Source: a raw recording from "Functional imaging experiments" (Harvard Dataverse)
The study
Two-photon imaging of one mushroom body output neuron type (MBON03, MBON04 or MBON22) in 27 tethered flies walking on an air-supported ball, each in five 5-minute trials: alone, before, during, and 1 h and 2 h after a second fly entered the arena. Flies were single- or group-housed (inferred from file labels).

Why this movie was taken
It is trial 2 of 5 for one single-housed adult female; the second fly is in a waiting room, out of sight. This fly's alone trial is its control. There is no timed stimulus, and walking is not shown. Three panels show one field of MBON22 (MBON-calyx) neurites: top, green, GCaMP6s (calcium); middle, GCaMP6s dF/F, black (0 or less) to pale yellow (3 or more), with F0 each pixel's 20th percentile in this movie and dim pixels damped; bottom, magenta, tdTomato, a calcium-insensitive structural marker. Single plane, 0.386 µm/pixel, orientation unknown; 300 frames 1.00 s apart, each a mean of 8 raw frames, rigidly aligned and smoothed; edges may be reflection-filled. Focal drift, deformation and bleaching are uncorrected, so changes shared with tdTomato may not be calcium. Brightness is not comparable between movies. The authors excluded the first minute because laser-scan onset appeared to affect fluorescence.

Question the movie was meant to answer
What is the calcium activity of MBON22 neurites while the second fly is out of sight, and does it differ from the alone trial?

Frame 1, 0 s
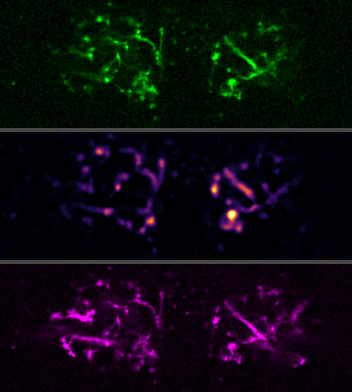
MBON22, typically one neuron per hemisphere, is an output neuron of the mushroom body. In other work its dendrites occupy the calyx, where Kenyon cells receive sensory input, mostly olfactory. Kenyon-cell activity should depolarise MBON22 and admit calcium, which GCaMP6s reports with a slow decay that blurs individual spikes. The trial asks whether this single-housed female's MBON22 activity changes while another fly waits out of sight; any cue that reached her, such as odour or sound, would be a guess, and the comparison is her alone trial.

Two arbors of thin branches and swellings flank a nearly empty gap, probably one per hemisphere across the midline. Calcium signal is already above the movie's baseline in many neurites, but unevenly: dF/F approaches the top of the scale in one compact swelling, is intermediate along a straight neurite in the same arbor, and is weaker in most other branches. tdTomato confirms that these are real processes, and also fills lateral branches with little GCaMP signal, which could reflect low resting calcium or unequal expression of the two proteins. This widespread elevation could be genuine activity, but it coincides with scan onset, in the minute the authors excluded, and focus could contribute, so it is not yet evidence of a social response.

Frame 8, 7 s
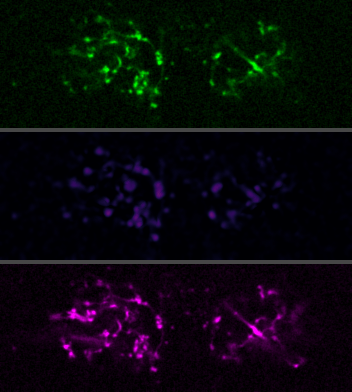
MBON22 shows no clear change in firing here; most likely the brain moved, bringing different depths of its arbors into the imaged plane. The compact swelling and the upper part of the straight neurite fade from the start and drop sharply between 6 and 7 s, in tdTomato as well as GCaMP6s, while other beads and short segments sharpen in both arbors. Because tdTomato does not sense calcium, and branches cannot remodel this fast, displacement explains the change best. Walking or other body movements can shift the brain in tethered flies, but the cause here is a guess.

Before the sharp step, the swelling's GCaMP6s had already fallen by nearly half, and its tdTomato fell by about the same fraction. The strong local elevation at 0 s therefore looks like a structure that was briefly in focus, not one losing calcium. One change is not shared: the thin lateral processes of both arbors, dim in GCaMP6s at first, brighten by roughly half within about 4 s while their tdTomato stays level. Calcium may be rising there, but it follows scan onset and could be a response to the laser. There is no sign of a social response.

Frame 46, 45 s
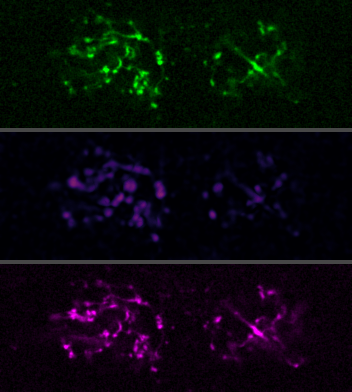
MBON22's central dendrites show no activation, but the thin lateral processes of both arbors, on the sides away from the midline, probably gain calcium. Compared with a closely matched view at 7 s, their GCaMP6s at 45 s is about 20 to 50% brighter while their tdTomato is roughly 20% dimmer, partly by bleaching. Focus and bleaching should dim both markers together, so a calcium rise on both sides is the simplest reading. In other work, MBON-calyx has dendrites in the posterior pedunculus and ventral lateral horn as well as the calyx [PMC4273437], so these processes may receive a different input; another labelled cell is also possible.

Stronger dF/F peaks in the denser arbor's central swelling near 15, 21, 30 and 41 s are not convincing. Each time its tdTomato rises in proportion while part of the upper branch and some lower beads dim, so the tissue probably moved back and forth to a similar depth. All this falls within the excluded first minute, so it cannot be attributed to the hidden fly.

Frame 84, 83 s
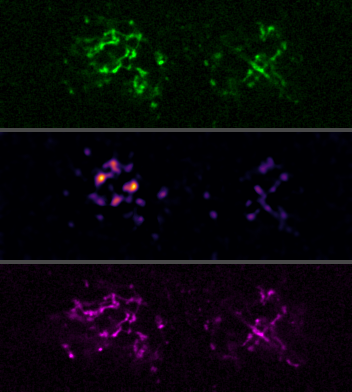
MBON22's central dendrites still show no convincing activation, but the lateral processes of both arbors carry a slow calcium rise. Their GCaMP6s climbs from about 45 s, runs some 30 to 50% above matched views from about 53 to 64 s, and is back by about 70 s, in step on the two sides, while their tdTomato hardly changes. Focus cannot do that. A shared input or internal state could drive both hemispheres together, but the rise begins inside the excluded minute and no cue was timed, so it cannot be called social.

The denser arbor's hot spots have a different cause. Between 64 and 70 s, both markers lose many outer and lower beads there, while upper and central branches sharpen into connected threads. dF/F climbs steeply in four spots along those threads, nears the top of its scale by 77 s and is similar at 83 s. Their tdTomato climbs in proportion, so these are dendrites moved into the plane, and a branch seldom in plane has a low F0, which inflates dF/F. A briefer shift near 58 s, also shared by both markers, had reversed by 64 s.

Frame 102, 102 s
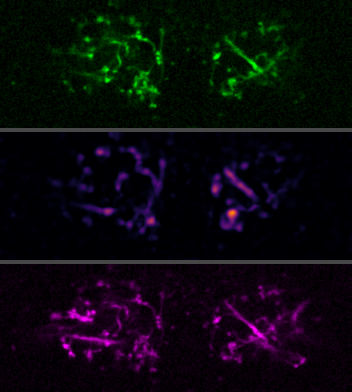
MBON22 activity probably stays close to steady here, while the brain moves its dendrites between depths. At 89 s the denser arbor's four hot spots fade and other beads and branches appear in both arbors, in GCaMP6s and tdTomato alike. By 92 s the earlier branches have returned with nearly the same dF/F, which persists through 99 s. That repeatability argues against a growing calcium response at this depth and supports a focus origin for the hot spots.

Between 99 and 102 s, both markers replace the threads with a different set of branches, and the opposite arbor's straight neurite sharpens. Its moderate dF/F, beside a brighter compact swelling, recalls the pattern at 0 s, so the tissue has probably returned near its starting depth. This strengthens the focus explanation for that early elevation, though some local calcium change remains possible. The denser arbor's long lateral process is strong in tdTomato but weaker in GCaMP6s, again suggesting low calcium or unequal expression. No social response can be inferred.

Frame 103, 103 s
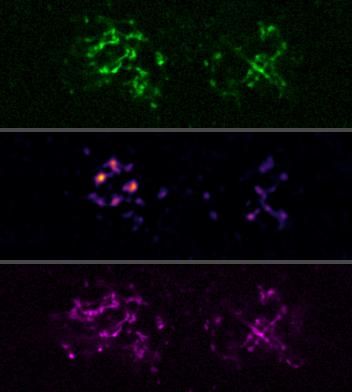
MBON22's dendrites have most likely moved back to the depth of the earlier hot spots; a burst of calcium is not needed to explain this step. Within one second the denser arbor swaps its beads and long medial branch for connected threads, and its long lateral process disappears, in tdTomato as well as, where labelled, in GCaMP6s. In the opposite arbor, the upper straight neurite and compact swelling fade in both markers, while the crossing branches below remain.

dF/F therefore jumps in several spots along the threads, resembling the pattern described from 77 to 99 s, and falls across much of the opposite arbor. Opposite changes on the two sides could suggest independent activity, but matching tdTomato changes make a shared displacement more likely. The return of the hot spots with the threads supports a low-F0 focus origin, though smaller calcium changes could be hidden. This step gives no evidence of a response to the unseen fly.

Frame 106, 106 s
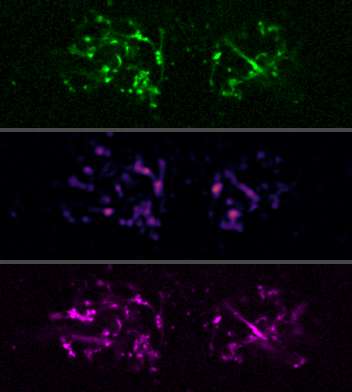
MBON22 shows no clear calcium event here; its dendrites most likely slide back toward the depth described at 102 s, this time over two to three seconds. At 104 s the denser arbor's threads are still largely in place while their hot spots weaken. By 105 s the threads have given way to beads, a curved branch and the long medial branch, and the opposite arbor's straight neurite has sharpened. tdTomato follows the same sequence, and its thick lateral processes again carry little GCaMP6s signal.

The hot spots' fading within two seconds could also fit GCaMP6s decay after a burst, so speed alone cannot separate calcium from motion; the shared structural change favours motion. From 105 to 106 s, dF/F rises slightly in a midline-facing swelling and a lower bead cluster of the opposite arbor. Local calcium could contribute, but tdTomato detail is still shifting. Nothing here indicates a response to the hidden fly.

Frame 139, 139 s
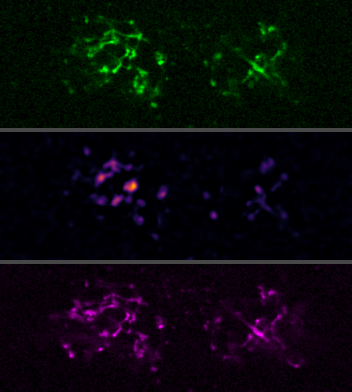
MBON22's lateral processes rise in calcium again on both sides, while the central dendrites stay level and pass back and forth through the imaged plane. From about 116 to 128 s the lateral GCaMP6s runs some 20 to 40% above matched views, in step in the two arbors and with little change in tdTomato, then settles by about 130 s. At 128 s tdTomato recovers nearly the same branches as at 106 s and the central dendrites are within about 5% in GCaMP6s, yet the lateral processes are some 40% brighter. A shared input or state could cause this; with no timed cue, a link to the hidden fly would be a guess.

The other changes follow focus. The opposite arbor's midline-facing swelling and lower bead cluster peak at 111 s together with their tdTomato, then fade by 117 s as the denser arbor's threads emerge. From 128 to 139 s the beads and medial branch give way to threads again, and the central swelling heats up in steps at 133 and 139 s, but its tdTomato rises in proportion, so no local calcium rise is needed there.

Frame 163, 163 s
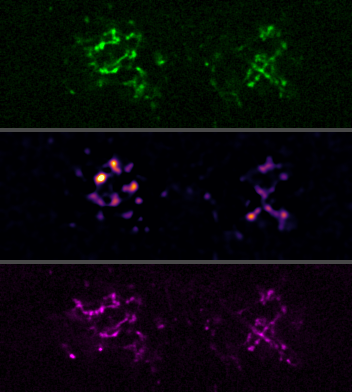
MBON22 most likely keeps its calcium fairly steady while its dendrites settle at another depth, where different branches cross the imaged plane. Between 151 and 155 s, the denser arbor loses outer beads and part of its midline-side cluster, and beaded threads sharpen in both markers. By 159 s, after a brief slip back near 157 s, the opposite arbor's straight neurite has given way to crossing, beaded branches.

dF/F rises along these newly focused branches on both sides, reaching the top of the scale in one upper swelling of the denser arbor. Such bilateral rises could reflect shared input to the two calyces, but tdTomato reveals matching structures, so low F0 in seldom-imaged branches is the simpler explanation. From 159 s the pattern barely changes through 163 s, with no obvious growth or decay of a calcium response.

Earlier, the central swelling dimmed at 143 s and partly recovered by 151 s, and its tdTomato did the same, so its heating and cooling follow depth and not calcium. None of this can be tied to the hidden fly.

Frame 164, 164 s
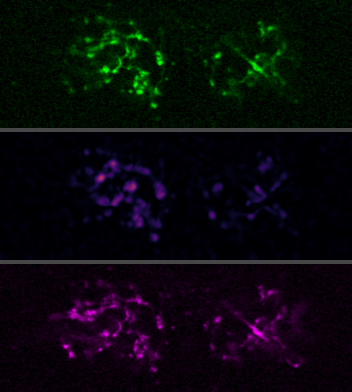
MBON22 shows no clear calcium event at this step; its dendrites have most likely jumped back toward the more often imaged depth. Within one second, the denser arbor regains its medial beads, lower bead cluster and long medial branch, and the opposite arbor's straight neurite replaces the beaded crossing branches. tdTomato makes the same exchange, which calcium cannot cause. Its lateral processes also return, still with little GCaMP6s signal.

The hottest swellings on both sides drop to low or intermediate dF/F, while weak dF/F spreads over the newly focused beads. A bilateral fall could mean that shared input to the calyces ended, and some calcium decline may be hidden here, but the simultaneous structural change is the simpler cause. The straight neurite is bright in raw GCaMP6s yet modest in dF/F, probably because those pixels are often bright and so have a high F0. This supports the low-F0 reading of the hot spots at 163 s and gives no evidence of a social response.

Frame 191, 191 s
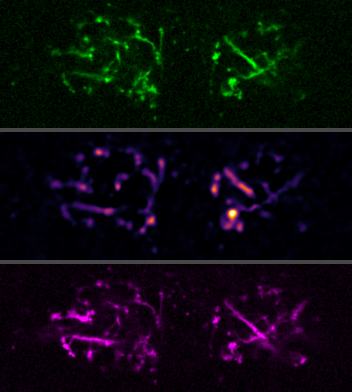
MBON22 probably keeps its calcium steady for most of this interval, then its dendrites move to a very different depth. By 169 s the denser arbor has lost medial beads and its threads are hot again. The hot spots then vary with depth: the brightest upper swelling gains dF/F by 173 s, collapses for about a second at 178 s as the commonly imaged beads flash back in both markers, and returns by 182 s, always in proportion to its tdTomato. By 187 s, both markers and the dF/F pattern closely match 169 s, so there is no lasting calcium change over those 18 s.

Between 187 and 191 s, both arbors exchange branches in GCaMP6s and tdTomato together. The opposite arbor's straight neurite and compact swelling return, with the swelling at the top of the dF/F scale, as near 0 and 102 s. This recurrence favours low F0 at a seldom-imaged depth, although added local calcium cannot be excluded. The denser arbor's lateral processes now show clear GCaMP6s, still weaker than tdTomato, so they do contain the sensor. No response to the hidden fly can be inferred.

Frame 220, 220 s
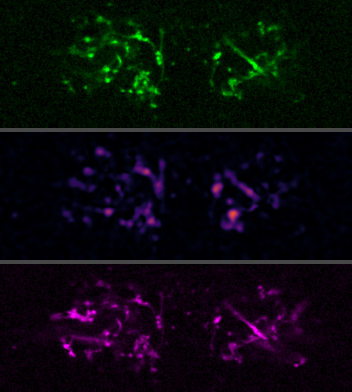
MBON22's lateral processes undergo their clearest calcium rise so far while the central dendrites stay level. From about 198 s, lateral GCaMP6s climbs in both arbors together; around 205 to 210 s it stands roughly 50% above matched views, and by about 217 s it is back. At 206 s it is some 40% brighter than at 191 s in nearly the same tdTomato structures, whose own brightness hardly changes, while the central dendrites show no comparable gain. Two hemispheres rising together suggest shared input or a brain-wide state; nothing timed links this to the hidden fly.

The rest is displacement. At 196 s, dF/F drops in both arbors, but tdTomato also loses the denser arbor's lower lateral process and the opposite arbor's crossing branch; by 201 s both, and the hot compact swelling, have returned. From 210 to 220 s the swelling and straight neurite lose dF/F gradually. This could suit declining calcium, but tdTomato fades by a similar proportion in the swelling and the neurite's upper part, and the 220 s view resembles 196 s, favouring slow brain displacement.

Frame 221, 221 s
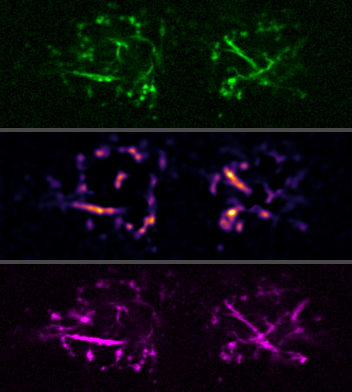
MBON22 shows no clear burst of activity here; its dendrites have most likely jumped to another depth, ending the slow drift of the previous seconds. Within one second the denser arbor loses its upper medial branch and many beads, while a forked central branch and the lower lateral process sharpen. In the opposite arbor, the crossing branch re-forms an X with the straight neurite. tdTomato makes the same exchanges. The returning lateral process and crossing branch suggest a depth near that of 191 to 210 s, though perhaps not exactly the same.

dF/F climbs on both sides, nearing the top of its scale in the lateral process, the upper straight neurite and the lower bead cluster. Shared input to both calyces could do this, but low F0 in seldom-imaged branches is simpler, especially as the midline-facing swelling and medial branch fall at the same moment. Added calcium cannot be excluded, and nothing here shows a response to the hidden fly.

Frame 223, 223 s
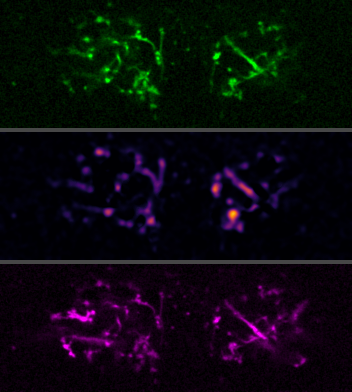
MBON22 shows no clear calcium event here; its dendrites most likely slide back from the depth reached at 221 s, mostly within the first second and more gently in the next. In the denser arbor the lower lateral process and forked central branch fade, while the upper medial branch and a neighbouring vertical branch sharpen into a fork and beads reappear. In the opposite arbor the crossing branch breaks up and the straight neurite loses its upper brightness. tdTomato follows each exchange, so the two-sided rise at 221 s now looks like a brief focus excursion.

The fall in dF/F on both sides could also fit GCaMP6s decay after shared input, but the midline-facing swelling and medial branch rise meanwhile, arguing against a common decline. The opposite arbor's lower bead cluster stays hot through 222 s, then eases, and the tdTomato of its compact swelling eases by about the same fraction, so no local calcium fall is needed. No response to the hidden fly can be inferred.

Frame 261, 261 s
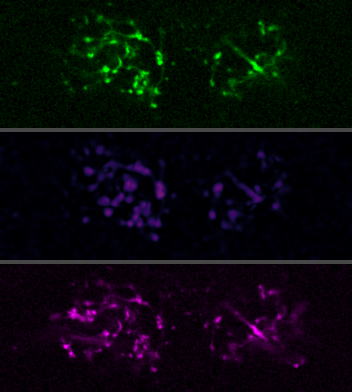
MBON22's central dendrites show no sustained activation here; they most likely rock between two depths with a rhythm. After 221 s, the depth with the sharp lower lateral process returns at about 228, 235, 243, 251 and 259 s, every 7 to 8 s and usually for a second or two. Each time the opposite arbor's lower bead cluster goes hot and tdTomato sharpens in the same branches. The jump at 243 s is the most abrupt: at 242 s dF/F is low and even, a second later it is high on both sides, and by 248 s it has largely eased. So regular a cycle suggests a repeated muscle or gut movement shifting the brain, though that is a guess.

Between visits dF/F is low, and by 261 s it is modest and even across many beads, as suits a commonly imaged depth with high F0. The lateral processes of both arbors dip briefly in GCaMP6s around 242 to 246 s, some 20 to 40% below matched views with steady tdTomato, so their calcium was probably at its lowest after the first minute. No response to the hidden fly can be inferred.

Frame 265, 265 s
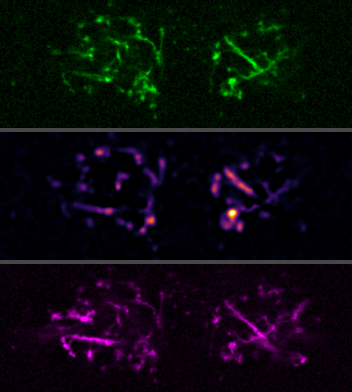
MBON22 shows no clear burst of activity here; its dendrites most likely move in steps back to a depth like that of 221 and 229 s. At 262 s the opposite arbor's lower bead cluster and midline-facing swelling rise in dF/F while the denser arbor's central swelling falls. Part of this reverses at 263 s, then the shift resumes and is largest between 264 and 265 s. By then tdTomato shows the lower lateral process sharp again, the crossing branch rejoined to the straight neurite, and a brighter lower bead cluster.

The cluster's climb to the top of the dF/F scale over four seconds could suit mounting calcium, and some may be added. However, it reached a similar level at 229 s alongside the same structures, and the denser arbor's central beads and swelling dim meanwhile. Low F0 at a less often imaged depth therefore explains the two-sided hot spots more simply than shared calyx input or a response to the hidden fly.

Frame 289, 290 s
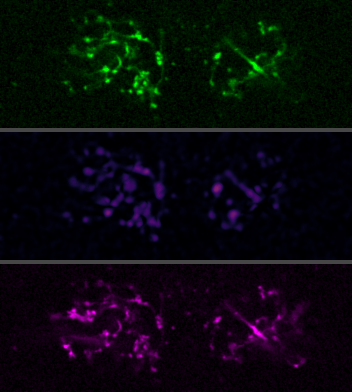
MBON22's central dendrites probably hold their calcium steady here while the brain keeps rocking between depths. By 269 s dF/F has dropped on both sides, most strongly in the opposite arbor's lower bead cluster, while tdTomato loses the sharp lower lateral process and the denser arbor's beads come into focus. The cluster then reheats near 272, 280 and 287 s, each time as that process sharpens, and cools within a second or two. With the earlier visits at 251, 259 and 265 s, this continues a cycle of roughly 7 s. A neuron firing in bursts could repeat like this, but tdTomato cycles too, so movement is the cause.

A two-sided fall could also mean shared calyx input ending, but dF/F returns to nearly the same level after each visit, in closely similar views at 277, 286 and 290 s. By 290 s the denser arbor's central swelling reappears and low, even dF/F recalls 261 s. The lateral processes show no clear calcium rise. Smaller calcium changes could be hidden by the motion. Nothing so far shows a response to the hidden fly.

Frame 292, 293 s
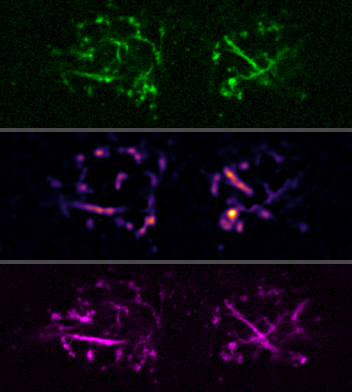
MBON22 shows no clear burst of activity here; its dendrites most likely drift slightly, then jump within one second to a depth like that of 221 s. From 290 to 292 s, the denser arbor's central swelling fades while the opposite arbor's midline-facing swelling and lower bead cluster gain a little dF/F, opposing changes that suit a small displacement. At 293 s, tdTomato shows the lower lateral process and forked central branch sharp again, and the crossing branch rejoined to the straight neurite, while the denser arbor's compact beads give way to other structures.

dF/F rises abruptly in both arbors, most in the lower bead cluster, the upper straight neurite and the lateral process, the same places as at 221 s. Shared calyx input could also raise both sides at once, and some calcium may be added, but the return of the hot spots with the same branches favours low F0 at a seldom-imaged depth. It is not evidence of a response to the hidden fly.

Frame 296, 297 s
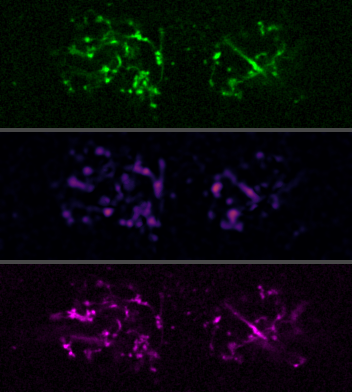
MBON22's central dendrites show no clear calcium event here, but the lateral processes of both arbors probably begin another rise. In a view at 297 s resembling 290 s, their GCaMP6s is about 50% brighter, on both sides, while their tdTomato is only some 15% brighter and the central dendrites are nearly unchanged.

Otherwise the dendrites slide back from the 293 s depth over about four seconds, a slower version of the 221 to 223 s return. In the denser arbor, the lower lateral process and forked central branch fade in both markers, while the upper medial branch and its vertical neighbour sharpen into a fork and compact beads reappear. In the opposite arbor, the crossing branch breaks up and the straight neurite's upper part dims. Its lower bead cluster stays hot through 295 s, then drops sharply by 296 s; GCaMP6s decay could contribute, but its tdTomato weakens too, and the medial fork gains dF/F meanwhile, arguing against shared calyx input ending. No response to the hidden fly is evident.

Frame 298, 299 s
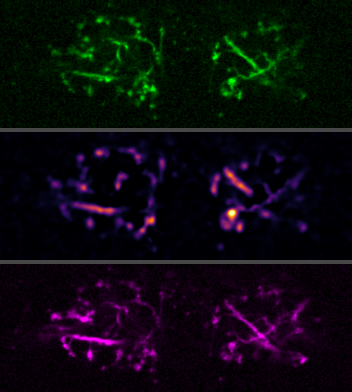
MBON22's central dendrites show no burst of activity here; they most likely creep for a second, then jump back to a depth like that of 221 and 293 s. Between 297 and 298 s the opposite arbor's lower bead cluster gains only a little dF/F. By 299 s tdTomato shows the lower lateral process and forked central branch sharp and the crossing branch rejoined to the straight neurite, while the denser arbor's upper medial fork weakens. This visit comes about 6 s after the last, so the rocking continues.

dF/F rises at these same places on both sides, and the lower bead cluster reaches the top of its scale. Shared calyx input could add calcium, but a hot spot that returns whenever its branch does is better explained by low F0 at a seldom-imaged depth. The lateral processes are different: their GCaMP6s is about 70% brighter than at 265 s in a similar view, with tdTomato only about 10% brighter, so their calcium is probably still raised on both sides. No timed cue links this to the hidden fly.

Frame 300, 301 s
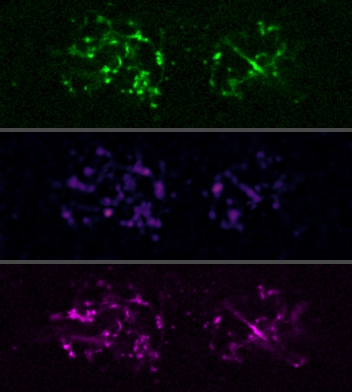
MBON22's lateral processes probably still hold raised calcium on both sides in these last two seconds: at 301 s their GCaMP6s is some 65% brighter than at 261 s in a closely matched view, with tdTomato only slightly brighter. The central dendrites match 261 s to within a few per cent.

Those dendrites most likely slide back from the 299 s depth to the commonly imaged one. At 300 s the denser arbor's lower lateral process and forked central branch fade in both markers while its medial fork sharpens, as at 223 and 297 s. By 301 s the fork gives way to compact beads, and the opposite arbor's crossing branch and upper straight neurite weaken, leaving low, even dF/F in most central branches. The opposite arbor's lower bead cluster cools over both seconds, which GCaMP6s decay could also produce, but its tdTomato dims too, so focus explains the fall better.

At matched depths, the central dendrites have stayed mostly steady over the trial while the lateral processes have risen and fallen together. Whether the hidden fly altered either needs comparison with the alone trial.

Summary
In other work, MBON22 collects Kenyon-cell input in the calyx and also has dendrites in the posterior pedunculus and ventral lateral horn [PMC4273437]. Here two arbors, probably one per hemisphere, behave as two compartments.

The central beaded dendrites stay nearly steady: compared at matched tdTomato views, their GCaMP6s mostly keeps within about 5% after the first minute. Their large dF/F swings are brain movement. tdTomato exchanges branches at the same moments (7, 103, 164, 178, 221, 243, 293 and 299 s), and low F0 exaggerates seldom-imaged branches. From 221 s the tissue revisits one depth about every 7 s.

The thin lateral processes of both arbors do change calcium. Their GCaMP6s rises by roughly 30 to 60% at about 53 to 64, 116 to 128 and 200 to 214 s and from about 295 s to the end, and dips near 244 s. The two sides move together (correlation about 0.9) while tdTomato stays almost level.

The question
While the other fly is out of sight, the central dendrites hold steady and the lateral processes show slow, bilateral calcium rises lasting 10 to 20 s. Steady does not mean silent, because dF/F cannot reveal a constant level.

In this fly's alone trial, the central dendrites rise slowly by about 20% on both sides between 60 and 130 s and then ease, which is not seen here. Lateral rises also occur there: a large one at 15 to 25 s, inside the excluded minute, then weaker ones near 70 to 80, 130 and 165 to 180 s. They are therefore not specific to a hidden fly. They look smaller after the first minute of the alone trial, but those processes were only about half as bright in its imaged plane, so the sizes cannot be compared fairly. One fly, different depths and no timed cue leave a social effect unproven.

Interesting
The bilateral lateral rises are the clearest calcium events. They could be MBON22 dendrites outside the calyx, driven by shared input or internal state, or another labelled cell type. Confidence in the calcium change is high, in its source low. Single-cell labelling and volumetric imaging with walking recorded would separate these.

Those processes carry much more tdTomato than GCaMP6s. Lower resting calcium or less sensor could explain it; a calcium-saturating control would tell.

The 7 s rocking late in the trial is secure; its cause, perhaps proboscis, gut or abdominal muscle, is a guess. Body video aligned to tdTomato depth would test it.

